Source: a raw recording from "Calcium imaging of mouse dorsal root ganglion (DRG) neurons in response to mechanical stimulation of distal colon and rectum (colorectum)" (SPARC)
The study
The authors removed mouse colorectum with its spinal nerves and T12 to S1 ganglia, kept them in warm Krebs solution, and imaged ganglia while stimulating the gut mechanically (distension, mucosal shear) or chemically, to characterise colorectal afferents and map where they lie.

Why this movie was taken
It is one of many recordings across ganglia, mice and stimuli. It shows the L1 ganglion of a male, 20.1 weeks, saline group. The file name suggests graded distension (15 to 60 mmHg), not confirmed; "lyr3" may mean a third focal layer. VGLUT2 sensory neurons express GCaMP6f (brighter when calcium rises); only a small share serve the colon. Widefield. Top: fluorescence, reduced in size. Bottom: same field, aligned, each spot's rise over baseline relative to its surroundings (black none, white 5%), lightly smoothed; it hides field-wide changes, and focus shifts, movement or debris can light it up. Rings or crescents there are probably dust. 178 frames over 0 to 31.9 s, one kept in 18, so brief events can be missed. Stimulus times and scale are not recorded.

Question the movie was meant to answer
Do any neurons in this ganglion change calcium during the recording, and if so where and when?

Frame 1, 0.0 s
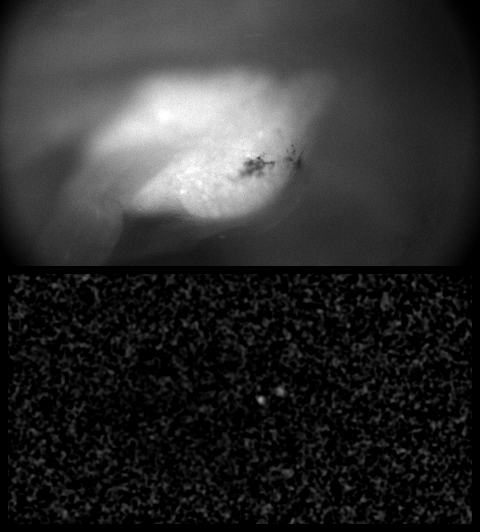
The L1 dorsal root ganglion holds the cell bodies of sensory neurons, each sending one axon branch to the periphery and another to the spinal cord. In colonic afferents, stretch or shear opens mechanosensitive channels in endings in the gut wall, and spikes travel centrally past the ganglion. Spikes that invade the soma open voltage-gated calcium channels; calcium binds GCaMP6f, which brightens within tens to hundreds of milliseconds and fades more slowly once firing stops. The experiment asks which somata respond to gut stimulation, probably distension here.

The ganglion glows above the surrounding tissue, with individual rounded somata resolved mainly in its lower lobe; the upper part is blurred, probably lying out of focus. Dark branched patches on the ganglion are probably melanocytes in its capsule, which would hide neurons beneath them.

Most of the ganglion shows no local calcium rise above noise, but two neighbouring soma-like spots beside the pigment already sit a few percent above baseline, the one farther from the ganglion's edge more strongly and matching a small bright spot in the raw image. They may be two neurons with ongoing firing or calcium left from earlier activity. A single frame cannot exclude focus drift or bleaching, nor tie them to the colon.

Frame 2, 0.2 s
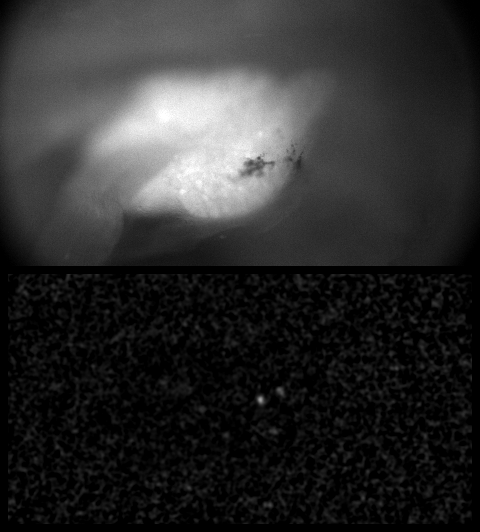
The same two soma-like spots beside the pigment remain above baseline, and no new neuron has clearly joined them. Their persistence at the same places while the surrounding speckle reshuffles makes camera noise an unlikely source. The spot farther from the ganglion's edge holds its level. Its neighbour looks slightly dimmer, but by no more than the flicker between frames, so this is not evidence that its calcium is falling.

A steady signal over 0.2 s fits either continued firing or slow calcium clearance from the soma, because GCaMP6f takes hundreds of milliseconds or longer to fade after a burst; a small focus offset would also look steady this briefly. A faint patch over the pigment barely exceeds the noise and could come from a slight shift of that dark edge. The rest of the ganglion shows no local response, so nothing yet marks a stimulus onset.

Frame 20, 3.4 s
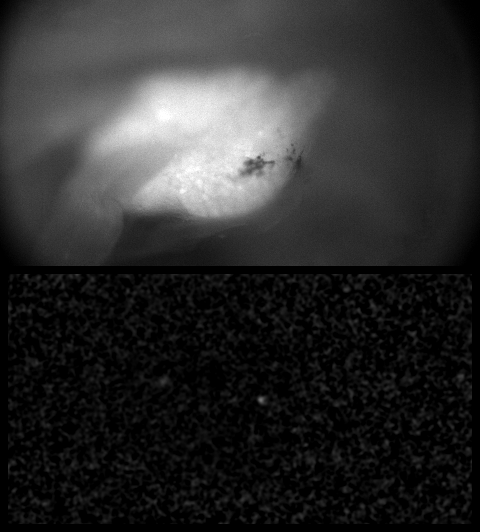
The steadier neuron beside the pigment probably fires repeatedly for nearly 3 s. Its calcium signal stays raised and climbs to its highest level, about 5% above baseline in the raw fluorescence, at 2.5 to 2.7 s, then falls over several frames to roughly half by 3.4 s. In other DRG recordings GCaMP6f usually returns to baseline within 1 to 2 s of a spike [PMC6513768], so a rise this long needs repeated calcium entry. The ganglion lurches by a small fraction of a soma's width at about 3.2 s, but the fall starts before that, so movement may have exaggerated it without causing all of it.

The neighbour beside the small pigment flecks fades to about 1% by 0.9 s, rebuilds to nearly 3% by 1.4 s and reaches baseline at about 3.2 s. The ganglion holds still through the rebound, so a second, weakly active neuron is more likely than tissue movement.

A faint patch over the bright area of the blurred upper lobe barely exceeds noise. No new neuron responds convincingly.

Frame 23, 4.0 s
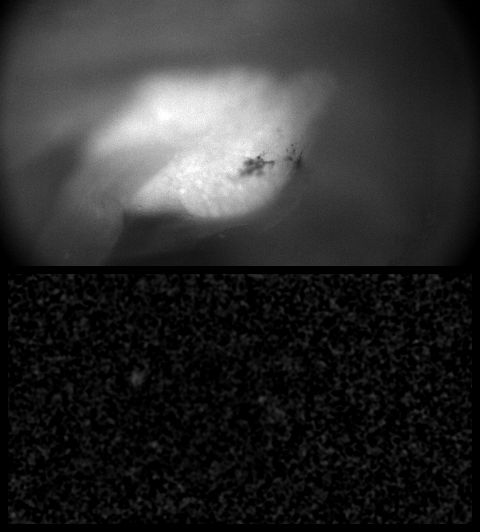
The neuron beside the pigment is probably clearing calcium after its firing slowed or stopped. Its signal falls step by step, from a few percent above baseline at 3.4 s to about 1% by 4.0 s, and its small bright spot in the raw fluorescence also becomes hard to see. The whole decline has taken a little over a second since it began at about 2.7 s. Such a fall suits GCaMP6f in these somata: pumps and buffers remove calcium while the indicator releases its own.

Tissue movement may add to it, because the ganglion lurched at about 3.2 s and has stayed slightly displaced. The faint patch on the upper lobe shifts toward the ganglion's edge instead of staying on one soma, and a diffuse haze appears near the pigment; both fit that displacement rather than new neurons firing. No other neuron shows a convincing rise, so a stimulus onset still cannot be identified.

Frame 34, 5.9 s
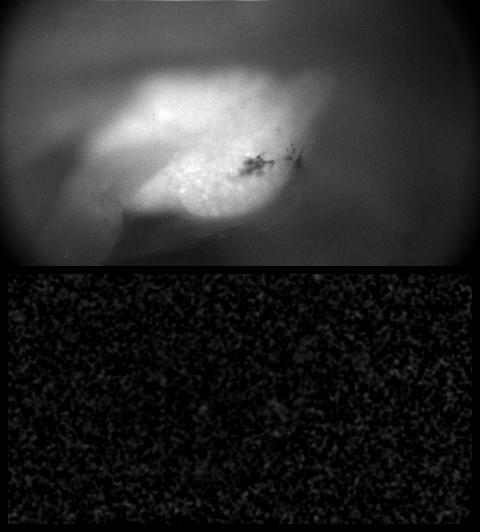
The pigment-side neuron's calcium signal probably rebounds briefly and then fades to baseline. A compact spot at the steadier neuron's position brightens from about 1% above baseline at 4.0 s to nearly 3% in the raw fluorescence at 4.3 s, then declines over about a second: still visible at 4.7 s, faint by 5.0 s and back at baseline by about 5.6 s. The decline seen before was therefore interrupted, so calcium clearance alone cannot explain it.

A single spike or short renewed burst could admit calcium through voltage-gated channels, with the soma then clearing it. A fade of about a second fits GCaMP6f in DRG somata, which usually return to baseline within 1 to 2 s [PMC6513768]. The ganglion moves only slowly here, so a position shift is a weaker explanation for so brief a rebound. The faint spots and haze near the pigment from 5.2 to 5.9 s change place rather than stay on one soma, which fits slight movement or noise better than new firing. The upper-lobe patch also fades by 4.7 s. No strong local rise remains at 5.9 s, and no group response marks a stimulus onset.

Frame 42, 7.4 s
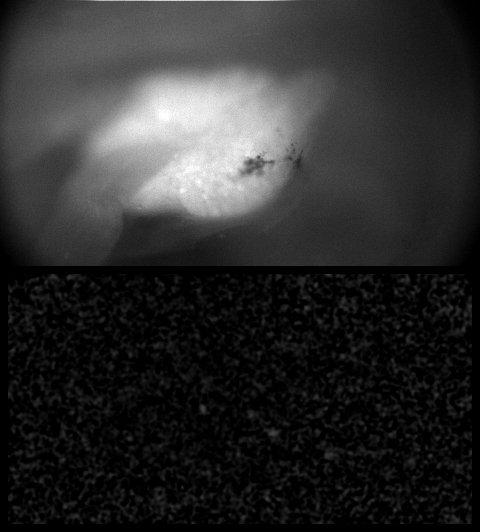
One small spot in the ganglion may mark a neuron with slightly raised calcium, though the rise is only about 1 to 2%. It lies well away from the pigment, at the border between the blurred upper lobe and the lower lobe. It is already faintly present at 5.9 s, keeps its place, is clearest around 7.0 to 7.2 s and is slightly weaker at 7.4 s. Occasional spikes could supply enough calcium entry to hold GCaMP6f just above baseline, but the rise is little larger than the fluctuations of silent somata.

A second spot becomes clearer from 6.5 s at the pigment's edge and persists to 7.4 s. It lies across the pigment from the neuron that was active at the start, so it is not that cell firing again. The ganglion is at its greatest displacement so far, and a shifted dark border could produce such a spot without any calcium entry. A faint patch at 7.4 s falls outside the ganglion, so it is unlikely to be a soma. With no sharp, shared onset, these weak signals do not identify a gut stimulus.

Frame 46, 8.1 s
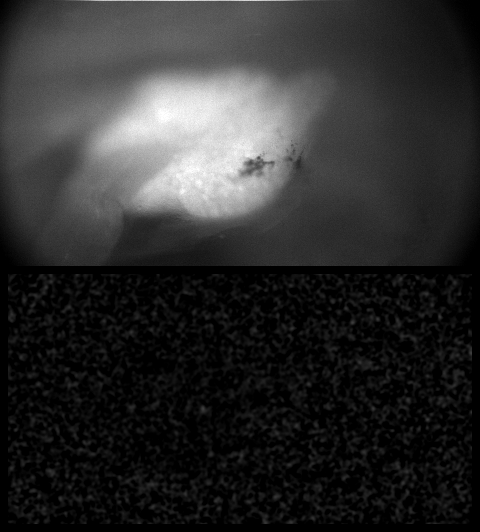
The ganglion slips back by a small fraction of a soma's width between about 7.5 and 8.0 s, ending a displacement that began near 3.2 s; movement of the attached gut or nerve could do this. Only the neuron at the border between the upper and lower lobes still shows a possible calcium rise. Its faint spot stays in the same place through 8.1 s, as it has since about 5.9 s. More than 2 s at one position makes random camera noise unlikely, and its survival through the slip argues against a pure position artefact. Occasional spikes, each adding a little calcium before the last has cleared, could hold GCaMP6f at this level.

The signal at the pigment's edge is still visible at 7.6 s, weakens by 7.7 to 7.9 s and is lost in the speckle at 8.1 s. It fades as the dark border returns toward its earlier position, so movement explains it better than a soma clearing calcium. The patch outside the ganglion is gone by 7.6 s, supporting its reading as noise. No new neuron joins.

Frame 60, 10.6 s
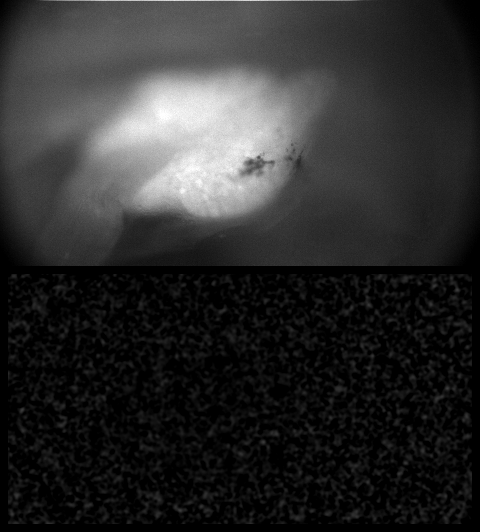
No neuron in the L1 ganglion shows a sustained calcium rise over these 2.5 s. The possible signal at the border between the lobes is only just visible at 8.5 s, is lost by about 9 s and does not clearly return by 10.6 s. If it came from occasional spikes, they probably stopped and the soma cleared its remaining calcium. A rise this small remains a weak candidate.

Faint spots flicker around the pigment. The one at its edge is visible at 8.5 s, fades, and returns over several frames from about 10.3 s. The return is not a single-frame flicker, but it starts as the ganglion begins to shift again by a small fraction of a soma's width, and the spot lies beside a dark border. Tissue movement therefore explains it better than a burst in one neuron. Without a shared rise, no stimulus response can be identified, although the ganglion's colonic afferents may lie outside this focal layer.

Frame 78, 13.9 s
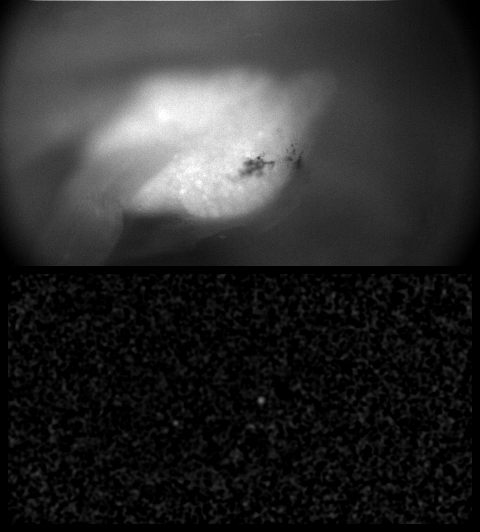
The neuron near the main pigment patch, the same soma that was raised at the start, probably begins a new calcium rise between about 12 and 13 s. Its compact spot is at noise level at 12.4 s, barely visible at 12.8 s, distinct by 13.1 to 13.3 s and about 2 to 3% above baseline at 13.9 s, matching a small bright spot in the raw fluorescence. A rise built up over about a second fits several spikes, each letting in calcium before the last has cleared. Its return at the same site without any clear group response favours ongoing or spontaneous activity.

The ganglion has settled after its shift near 11 s and holds still as this soma brightens, and its texture is no sharper beyond frame-to-frame variation, so movement or refocusing is an unlikely cause. A weaker spot right at the lobe border, farther from the pigment than the earlier border candidate, is distinct at 13.7 and 13.9 s. The spot at the pigment's edge is clearest at about 11.2 s, close to the time of the shift, so it is probably an artefact. One responding neuron cannot establish a gut stimulus.

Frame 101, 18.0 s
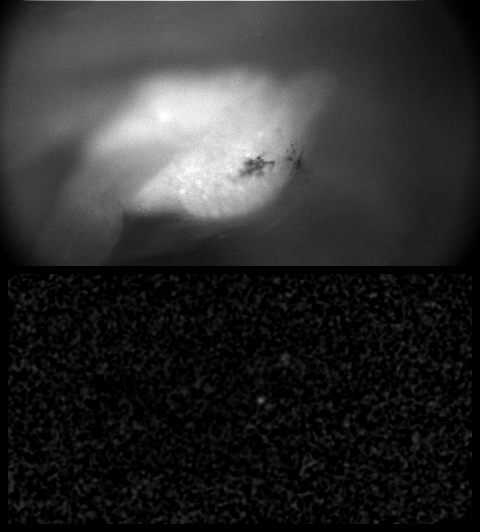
The neuron near the main pigment patch probably fires in repeated bouts rather than one sustained train. Its compact spot falls from clearly raised at 13.9 s to faint at 14.4 s, flickers through about 15.1 s, then rebuilds through 15.9 and 16.6 s and is clear again at 17.3 and 18.0 s. Calcium clearance during a pause, followed by new entry with renewed spikes, would fit these changes over about a second. The return to one soma-sized site makes random noise unlikely.

The neighbour beside the small pigment flecks gives two smooth, weak rises of about 2%, near 15.3 and 16.5 s, with a dip at 15.9 s, and is back near baseline by 17.3 s. The ganglion is almost still during the first, so brief firing is now likelier than movement of the flecks. At the lobe border, the spot first seen at 13.7 s stays faintly raised to about 17 s, and a soma just inside the lower lobe beside it shows a brief rise near 14.8 s; both reach only about 2% and may be weakly active neurons. A diffuse patch toward the ganglion's upper edge at 18.0 s does not yet count. With no shared onset, intermittent ongoing firing fits better than a gut-evoked response.

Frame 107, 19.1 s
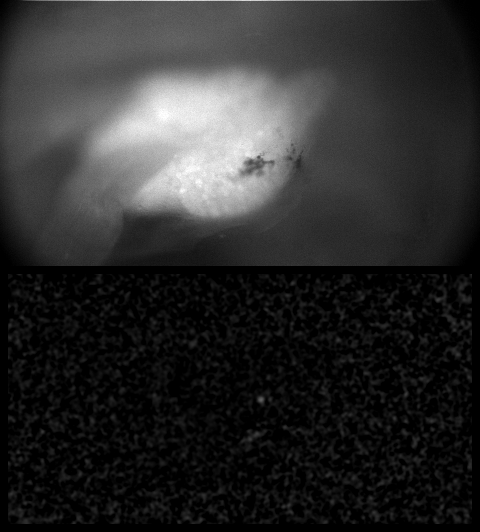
The neuron near the main pigment patch probably fires a further short burst within its ongoing bout. Its compact spot brightens from 18.0 s to a peak at about 18.4 to 18.6 s, roughly 3 to 4% above baseline, then dims stepwise from 18.7 s until at 19.1 s it is back near its 18.0 s level. A rise over about 0.4 s and a fall over a similar time suit several spikes admitting calcium, followed by clearance as firing slows. It does not reach baseline, so some firing or leftover calcium probably remains. The spot stays round and in place, which favours one soma, though a brief focus wobble could still mimic this.

The patch toward the upper edge fades by 18.6 s without becoming soma-like. A faint elongated streak over the pigment at 18.9 and 19.1 s suggests slight movement of its dark edges. No other neuron joins the rise, so nothing points to a gut-evoked response.

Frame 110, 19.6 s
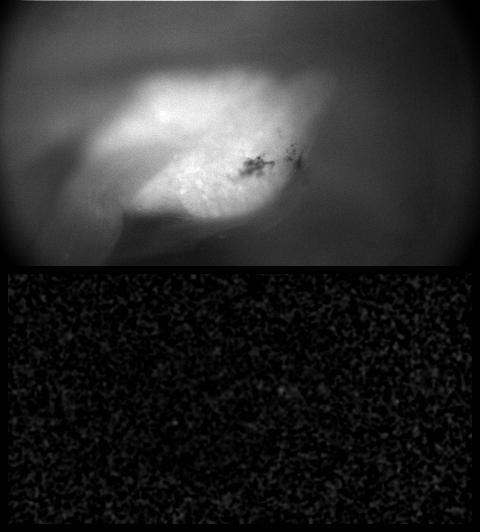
The neuron near the main pigment patch has probably stopped firing and is clearing the calcium left from its last burst. Its spot is about half as strong by 19.3 s and nearly lost in the speckle by 19.5 s, ending a decline of about a second from the peak at about 18.5 s. That pace fits calcium removal and GCaMP6f unbinding with little new entry, so the signal remaining at 19.1 s was more likely leftover calcium than continued firing.

As it fades, a faint spot appears beside the small pigment flecks, where the neighbour rose weakly before. It builds from 19.3 to 19.6 s but reaches only about 1 to 2%. This neuron could be starting to fire, but the ganglion is sliding back after a small lurch that peaked at about 18.9 s, so the opposite changes at adjacent sites fit tissue movement too. A dot at the lobe border, faint at 19.5 and 19.6 s, coincides with the site that was weakly raised earlier but does not yet count. Nothing resembles a shared stimulus response.

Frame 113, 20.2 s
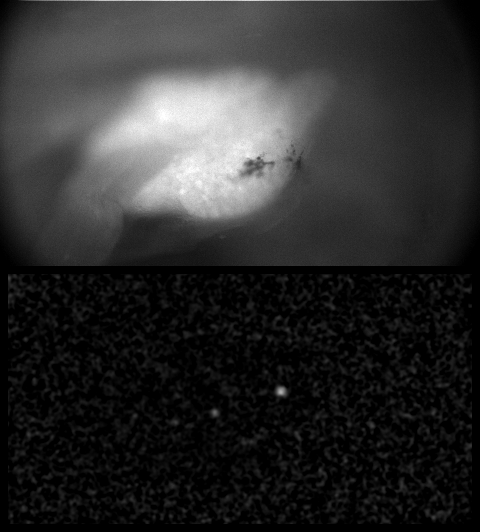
The neuron beside the small pigment flecks probably fires a train of spikes that loads its soma with calcium. Its spot grows stepwise from about 1% above baseline at 19.6 s to roughly 3 to 4% at 20.2 s, becoming round and compact without moving. A climb still under way after more than half a second suits repeated spikes opening voltage-gated calcium channels faster than the soma can clear the calcium.

A third soma-sized spot, deeper in the ganglion between the main pigment patch and the lobe border, becomes distinct at 20.0 s and reaches about 2 to 3% at 20.2 s, a size and speed that a single spike or brief burst could give. A weaker dot persists at the lobe border. The rises overlap while the ganglion slides by a fraction of a soma's width, having reversed direction near 19 s. Other distension recordings of this ganglion show tissue movement at about this time, so a pressure step may be pulling on the nerve and driving these cells together. Movement could also distort the small signals, and most somata stay silent, so this is suggestive and does not establish a stimulus response.

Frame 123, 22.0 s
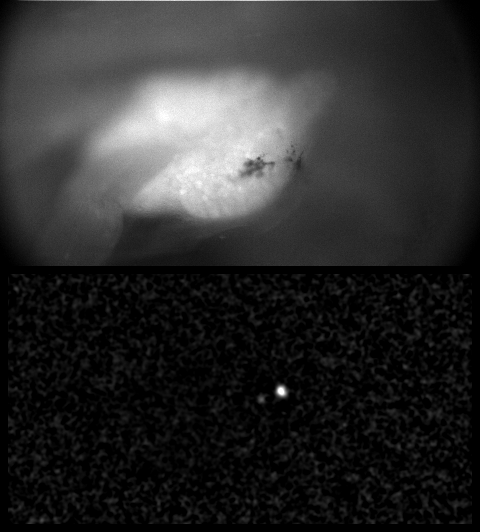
The neuron beside the small pigment flecks probably keeps firing, and its soma gains calcium faster than it can clear it. Its signal holds near 3 to 4% until about 20.9 s, climbs through 21.1 to the 5% display limit at about 21.4 s, dips slightly at 21.6 s and is at the limit again at 22.0 s, when the raw fluorescence stands about 8% above baseline. Such a stepwise rise over more than two seconds, at one compact site, suits a spike train of varying rate and is the strongest evidence of activity so far. The ganglion stops sliding by about 21 s and its texture does not sharpen, so the later climb cannot come from movement or refocusing.

The deeper soma toward the lobe border instead fades by 20.7 s and is lost by about 21.3 s, a transient of roughly a second that fits one spike or a short burst and weakens the idea of a sustained shared input. The weak dot at the border also goes by about 21.2 s. A faint spot next to the active neuron emerges from 21.6 to 22.0 s, probably the neuron near the main pigment patch resuming activity. The responses remain too few and too poorly synchronised to identify a gut stimulus.

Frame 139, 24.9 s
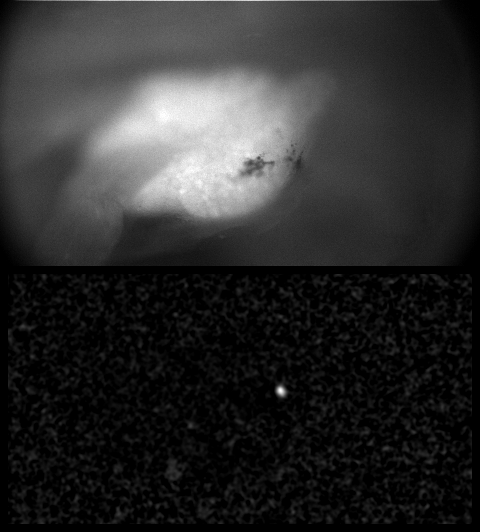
The neuron beside the small pigment flecks probably sustains its spike train until about 23.8 s, then slows, so calcium clearance begins to outpace entry. Its soma stays above the 5% display limit, but the raw fluorescence shows it still climbing, from about 8% above baseline at 22.0 s to about 13% at 23.6 s. It then falls to about 8% by 24.3 s and 6% at 24.9 s. In DRG somata, closely spaced spikes sum their GCaMP6f transients [PMC6513768], and such summation would explain a climb lasting over four seconds. The ganglion is nearly still throughout the climb and the first part of the fall; it slips back only at about 24.6 s, so movement explains neither.

The neuron near the main pigment patch gives a weak rise of about 2% until 23.0 s and is lost by 23.4 s, so its resumption was brief. A diffuse patch at the lower lobe's edge appears from about 24.7 s with that slip, which fits movement better than firing. A single strongly active neuron could be a sparse colonic afferent or be firing spontaneously; without stimulus times, this cannot be settled.

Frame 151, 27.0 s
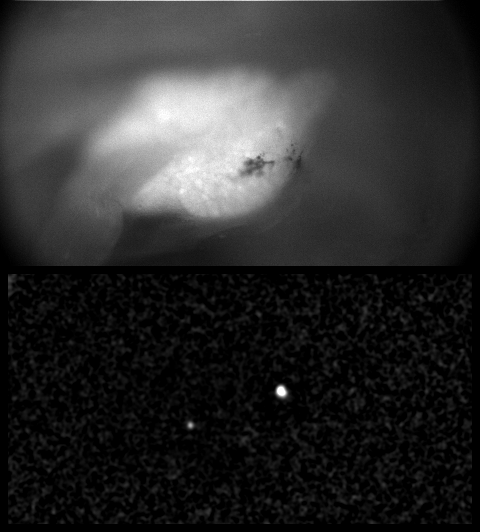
The neuron beside the small pigment flecks probably slows its firing until about 25.5 s and then starts a second bout, somewhat weaker than the first. Its raw fluorescence dims to about 4% above baseline without reaching it, then climbs from about 25.8 s, passes the display limit at about 26.2 s and stands near 11% at 27.0 s, against a first peak of about 13%. Renewed spikes would be adding calcium to what the soma had not yet cleared.

A soma just inside the lower lobe, near its border with the upper lobe, rises too. It is a different cell from the earlier border candidates. Only faintly raised at 24.9 to 26.3 s, it becomes compact and distinct at 26.7 and 27.0 s, at about 3 to 4%. This later start could reflect a higher threshold under shared gut input, or unrelated firing.

The diffuse patch at the lower lobe's edge fades after about 26.3 s. The ganglion holds nearly still from 25.0 to 26.8 s, while both rises begin, and its texture does not change measurably, so movement or refocusing is an unlikely cause. Two cells still do not identify a stimulus.

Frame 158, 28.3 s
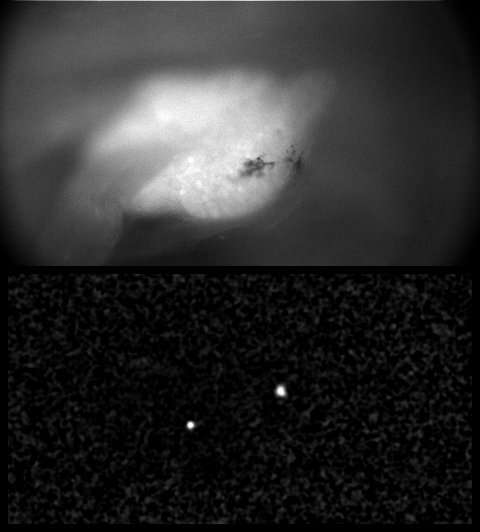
The lower-lobe neuron near the border is probably firing a sustained spike train, admitting calcium faster than its soma can clear it. Its compact spot brightens from about 4% at 27.0 s to a peak of about 7% in the raw fluorescence at 28.1 s and barely falls by 28.3 s, and a small bright soma now stands out at its place. This makes it a convincingly active neuron.

The neuron beside the small pigment flecks looks steady at the display limit, but its raw signal peaks at about 27.0 s and has fallen from about 11% to about 7 to 8% by 28.3 s. Its firing has probably slowed, so clearance begins to win. The ganglion lurches at about 27.2 s and then slides steadily, close to the time of movement in other distension recordings of this ganglion, so a pressure step is possible here. Because the two somata change in opposite directions during the slide, and both rises began before it, movement alone is unlikely to explain them.

Overlapping activity could reflect shared gut input reaching afferents with different thresholds or adaptation, but independent firing fits too. No other neuron joins.

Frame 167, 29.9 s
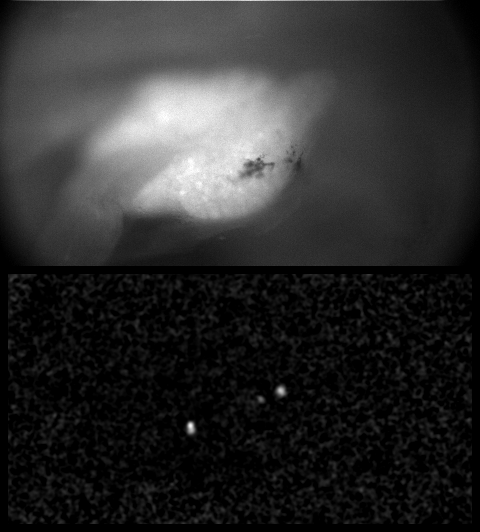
The neuron beside the small pigment flecks probably keeps firing at a reduced, steady rate and slows again near the end of this interval. Its calcium signal holds near 7 to 8% above baseline in the raw fluorescence from 28.3 to about 29.4 s, then falls to about 5% at 29.9 s as clearance overtakes entry.

The neuron near the main pigment patch probably resumes firing: its spot, absent at 28.8 s, is faint at 29.2 to 29.4 s and builds to about 2 to 3% by 29.7 to 29.9 s. Its rise beside a fading neighbour suggests separate firing patterns.

The lower-lobe neuron weakens somewhat by 29.2 to 29.4 s, so its firing probably eased, and then partly recovers. At 29.7 and 29.9 s a second rounded spot appears against its lower side, rising from baseline to about 4% within about 0.4 s, so the signal there becomes elongated. The ganglion is only sliding slowly, which cannot produce so abrupt a change, so an adjoining soma has probably fired one or a few spikes. Four sites are now raised together, but their staggered timing still identifies no common gut stimulus.

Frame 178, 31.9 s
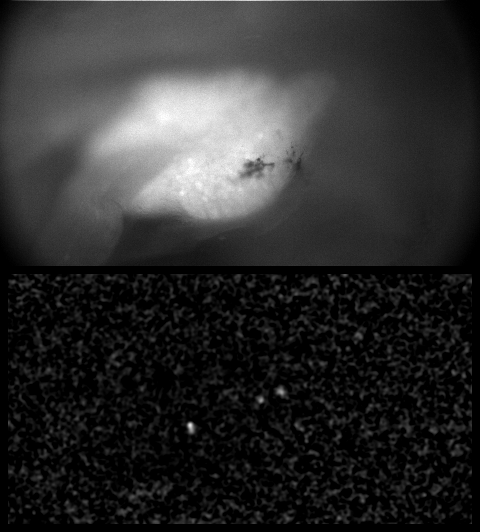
The neuron beside the small pigment flecks probably nearly stops firing, and its soma clears most of its calcium load. Its raw signal falls stepwise from about 5% above baseline at 29.9 s to about 2% by 31.0 to 31.5 s, slow enough for calcium removal and GCaMP6f unbinding. It then rises to about 4% in the last two frames, which may be new calcium entry, though speckle is stronger in the last one.

The lower-lobe neuron stays active at about 4 to 5%. Its neighbour behaves as a separate soma: it fades to about 1% by 31.0 s, then jumps to over 4% within about 0.4 s, peaking at 31.5 s, while the first changes little. One or a few spikes could do this, and most of the rebound here belongs to this adjoining cell. The neuron near the main pigment patch dims to about 1 to 1.5% without quite disappearing and rises again from 31.5 s, consistent with brief bouts.

Overall, four somata show convincing calcium changes: the two beside the pigment and two touching cells in the lower lobe. Their staggered bouts cannot separate gut-evoked from ongoing firing without stimulus times.

